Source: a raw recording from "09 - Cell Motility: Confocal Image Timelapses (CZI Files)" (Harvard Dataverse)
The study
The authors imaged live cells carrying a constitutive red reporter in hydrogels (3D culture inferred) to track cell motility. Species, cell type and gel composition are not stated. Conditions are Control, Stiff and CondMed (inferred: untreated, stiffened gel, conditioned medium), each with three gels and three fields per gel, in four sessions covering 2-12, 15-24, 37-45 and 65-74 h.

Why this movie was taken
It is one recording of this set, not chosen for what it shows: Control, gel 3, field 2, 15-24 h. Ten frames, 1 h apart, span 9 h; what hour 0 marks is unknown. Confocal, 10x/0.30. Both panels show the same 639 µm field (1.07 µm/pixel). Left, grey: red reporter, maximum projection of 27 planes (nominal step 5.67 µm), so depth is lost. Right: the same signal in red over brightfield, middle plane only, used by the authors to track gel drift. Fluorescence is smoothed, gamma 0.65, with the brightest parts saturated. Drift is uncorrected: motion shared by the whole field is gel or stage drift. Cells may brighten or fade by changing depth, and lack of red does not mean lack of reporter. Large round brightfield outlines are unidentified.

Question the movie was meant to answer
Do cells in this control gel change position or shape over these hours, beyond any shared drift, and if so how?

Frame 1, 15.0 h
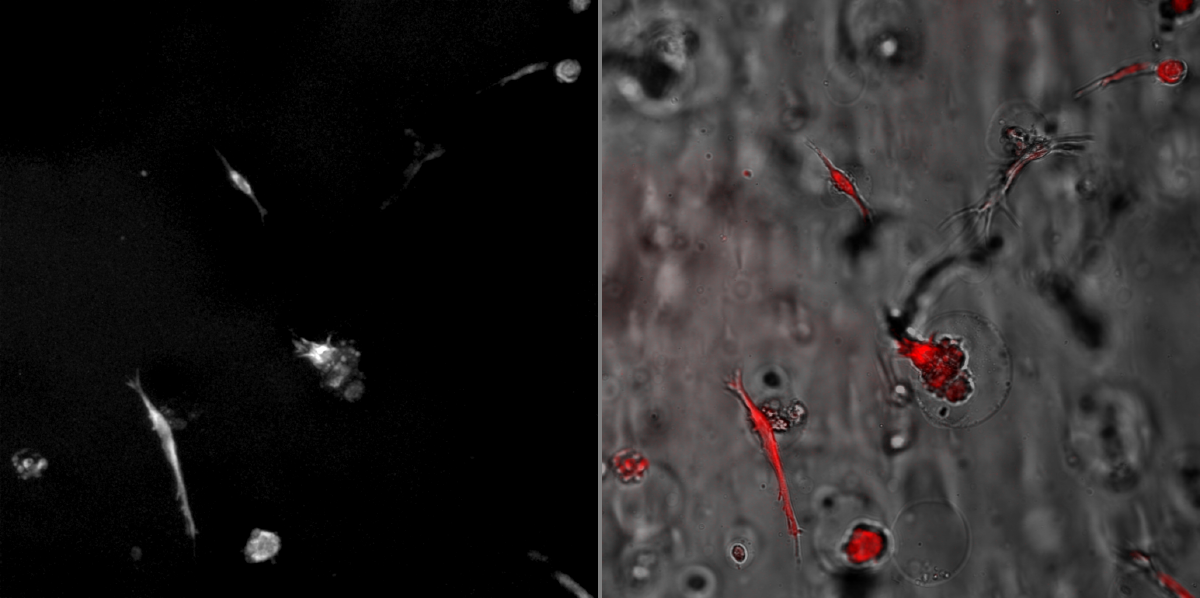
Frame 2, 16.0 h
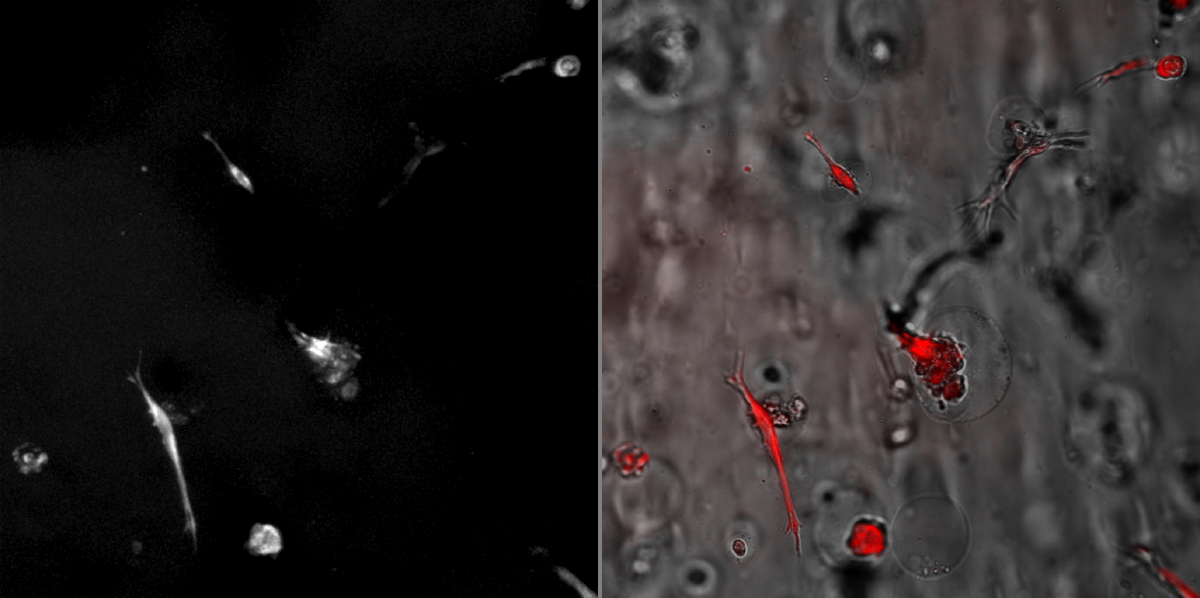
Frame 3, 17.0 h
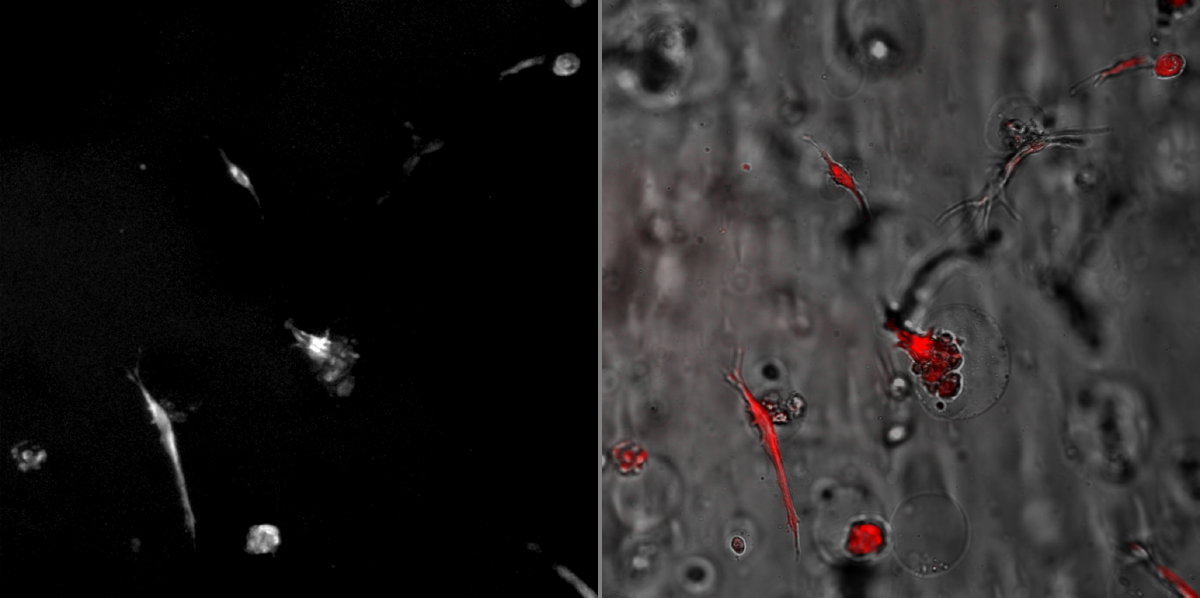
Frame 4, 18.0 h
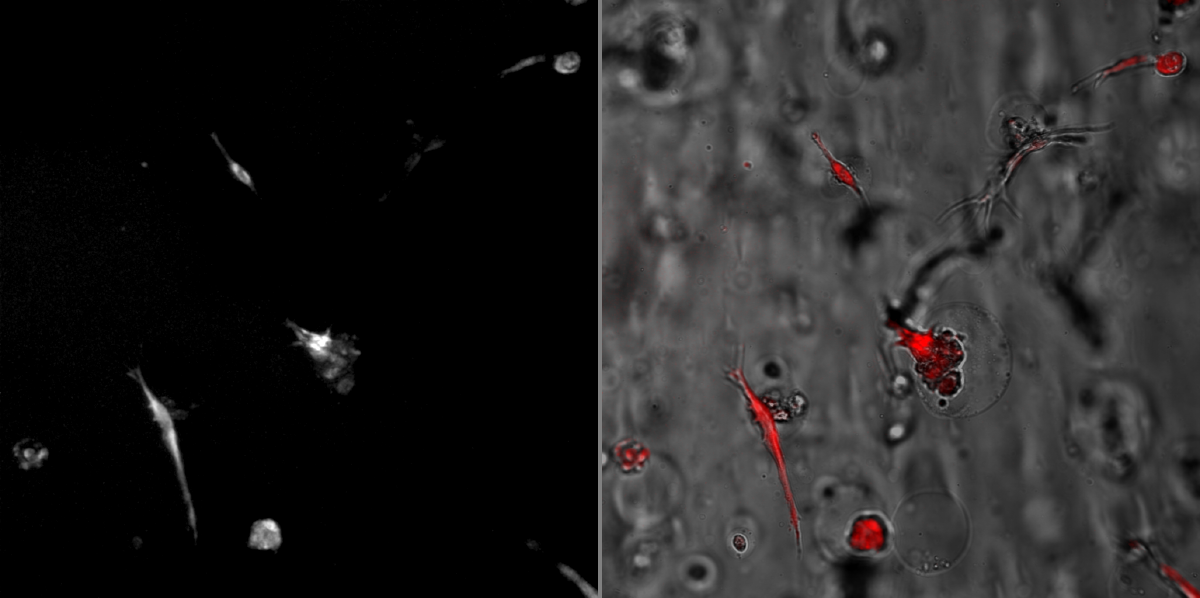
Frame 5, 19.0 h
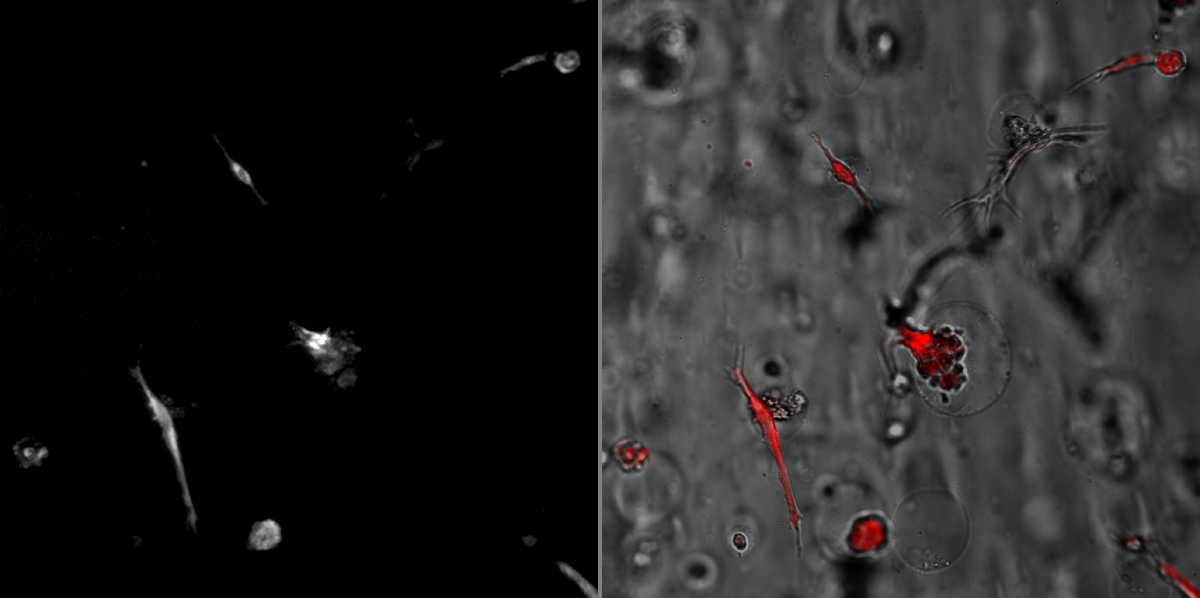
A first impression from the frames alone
Short spindle alternates its ends at nearly every hourly frame around an almost still body. Seen: the lower process is short at 16, 18, 20 and 22 h and long at 17, 19, 21 and 23 h, often with the opposite change in the upper process, while the body follows the gel. The pattern loosens at 23 h, when the lower process extends without an equal upper retraction, and breaks at 24 h, when it stays long and the upper tip draws in. Known: mesenchymal cells in 3D matrix can cycle protrusion and retraction at both ends. Inference: two anchored ends compete for a limited pool of cytoplasm or contractile activity. A two-frame period is the fastest that hourly sampling can show, so the true cycle may be much faster and aliased. Compact neighbours do not alternate, which argues against a whole-field focus jump, but tilt of this thin cell in depth remains possible.

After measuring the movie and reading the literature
One gel-bound cell seesaws between its two ends
In pictures taken an hour apart, one small spindle-shaped cell in a gel stayed almost in place for about seven hours while its two arms took turns being long and short; its true rhythm and its cause are unknown.

The tests that would settle cause and rhythm could not be run: 3D arm length from the raw stack, imaging every 1-2 min, and inhibitors. What follows concerns 1 of 14 elongated cells measured; 0 of 11 in five other movies and neither neighbour behaves this way.

This small bipolar spindle stays within about 1 µm of its mean position in the gel while its arms change length in opposite directions. At background+20, the upper arm reads 43, 61, 35, 52, 35, 57, 39, 62, 54, 47 µm and the lower 43, 22, 35, 23, 44, 25, 47, 26, 37, 43 µm, 15-24 h. The arms alternate in opposition at 7 of 7 steps to 22 h, then the pattern ends with both arms out.

Brightfield gives an independent check. Texture in both arm zones separates odd from even frames completely, in opposite directions (p = 0.029 each, the minimum for eight frames), whereas 12 of 12 strips beside the cell show nothing. That argues against a whole-field focus jump, display scaling or frame-order artefact. Projection hides depth, and brightfield is one plane, so swinging of arms in depth is not fully excluded; it would need about 60 degrees of tilt, repeated and opposite at each end. Averaging is not involved.

Some measurements weaken the picture. High thresholds lose the thin arms: only 5 of 7 steps remain opposite and the level correlation vanishes or turns positive. At 18-19 h the upper arm mainly thins, shortening 1-4 µm at low thresholds. At 22-23 h its shortening is 3-9 µm and background-dependent. Red in the two arms is only weakly anticorrelated (r = -0.33) and its sum is not constant. Summed length is steadier than re-paired frames at low thresholds (p = 0.014-0.025) but not at high ones. A turning-point count is not significant (p = 0.17), and correction for choosing one cell of 14 leaves regularity only modestly supported.

I therefore hold that the alternating shape change is real, that coupling between ends is likely but inferred, and that the shared resource and the period are unknown. A cycle near 2 h and a faster, phase-stable cycle look the same at hourly sampling. Outlines beyond the retracted red may be gel channels or thin threads.

The record does not mention it, and no paper is linked. Anti-phase ends are known: melanoma cells on posts, modelled as competition for limited GTPases (PMC5436877), and seesawing arms on networks (PMC12757058). Non-migrating fibroblasts in cell-derived matrix show in-phase force cycles (PMC9395190), a different quantity. What is left as new is one example in a 3D hydrogel.

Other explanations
1. Whole-field focus, display or acquisition alternation (about 2%). For: parity matches frame order. Against: 12 of 12 displaced brightfield strips show no parity, other regions share none in red, 2 of 2 neighbours none. Brightfield sharpness turns often (7 of 8) in the spindle and round-cell windows, without a shared order.

2. Tilt of arms in depth, or projection (about 5%). For: the projection hides depth, and brightfield is one plane, so an arm swinging out of focus would also vanish there. Against: red is projected over nominally 147 µm with the body in focus mid-stack, so leaving the stack is unlikely; shortening 45 to 23 µm by tilt needs about 60 degrees, repeatedly, opposite at the two ends. Needs the raw stack to exclude.

3. Drift or thresholding (about 2%). Against: body within about 1 µm; brightfield needs no threshold. Threshold does govern individual steps (18-19, 22-23 h).

4. Real but independent end fluctuations that alternate by chance (about 15%). For: picked after viewing; 1 of 14 cells, so p = 0.002-0.012 becomes about 0.03-0.15. Against: opposite at 7 of 7 steps.

5. Faster, phase-stable cycle aliased by hourly frames (about 35%; compatible with coupling). For: published force cycles of about 5-10 min. Against: it must hold phase for seven hours.

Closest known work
Nearest: PMC5436877 (opened in passages). Models melanoma cells on fibronectin-coated posts in which lamellipodia at opposite ends oscillate out of phase (experiments by Park et al. 2017, not opened); explanation is competition for limited GTPases with slow matrix feedback. Same: anti-phase ends on one axis. Left as new: a single example in a 3D hydrogel with an almost still body; no new mechanism.

PMC12757058 (opened in passages): seesaw oscillations between competing arms of HUVECs on hexagonal networks. Same: competing arms. Differs: branched, migrating.

PMC9395190 (opened in passages): NIH3T3 in cell-derived matrix; says mesenchymal cells cycle protrusion/retraction at both ends. Matrix force cycles 5-10 min; non-migrating cells show no phase shift between ends. Differs: arm length, not matrix force, measured here.

PMC2764386 (opened in passages): fibroblasts in collagen extend and retract on the spot; no anti-phase in passages read.

PMC3857815 (opened in passages): fibroblasts and HT-1080 in degradable PEG gels; no alternation in passages read.

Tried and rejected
- High thresholds (+25, +30, +45; 13-16% of peak): weaken or lose the pattern; they miss thin arms, but this counts against precise lengths.
- Turning-point count: too weak (p = 0.17).
- Conservation of red material: not shown; arm sum varies about 32%, and red follows a session-wide dip at 19-20 h and rise later.
- My claim of a clear upper retraction at 22-23 h: withdrawn; depends on threshold and background.
- My claim that signs held at seven of ten thresholds: corrected to six.
- Common odd/even artefact: none found in 12 control strips.
- Other cells: none of 13 alternates. Some axes cross clumps, dim cells or several processes, so absence there is approximate.

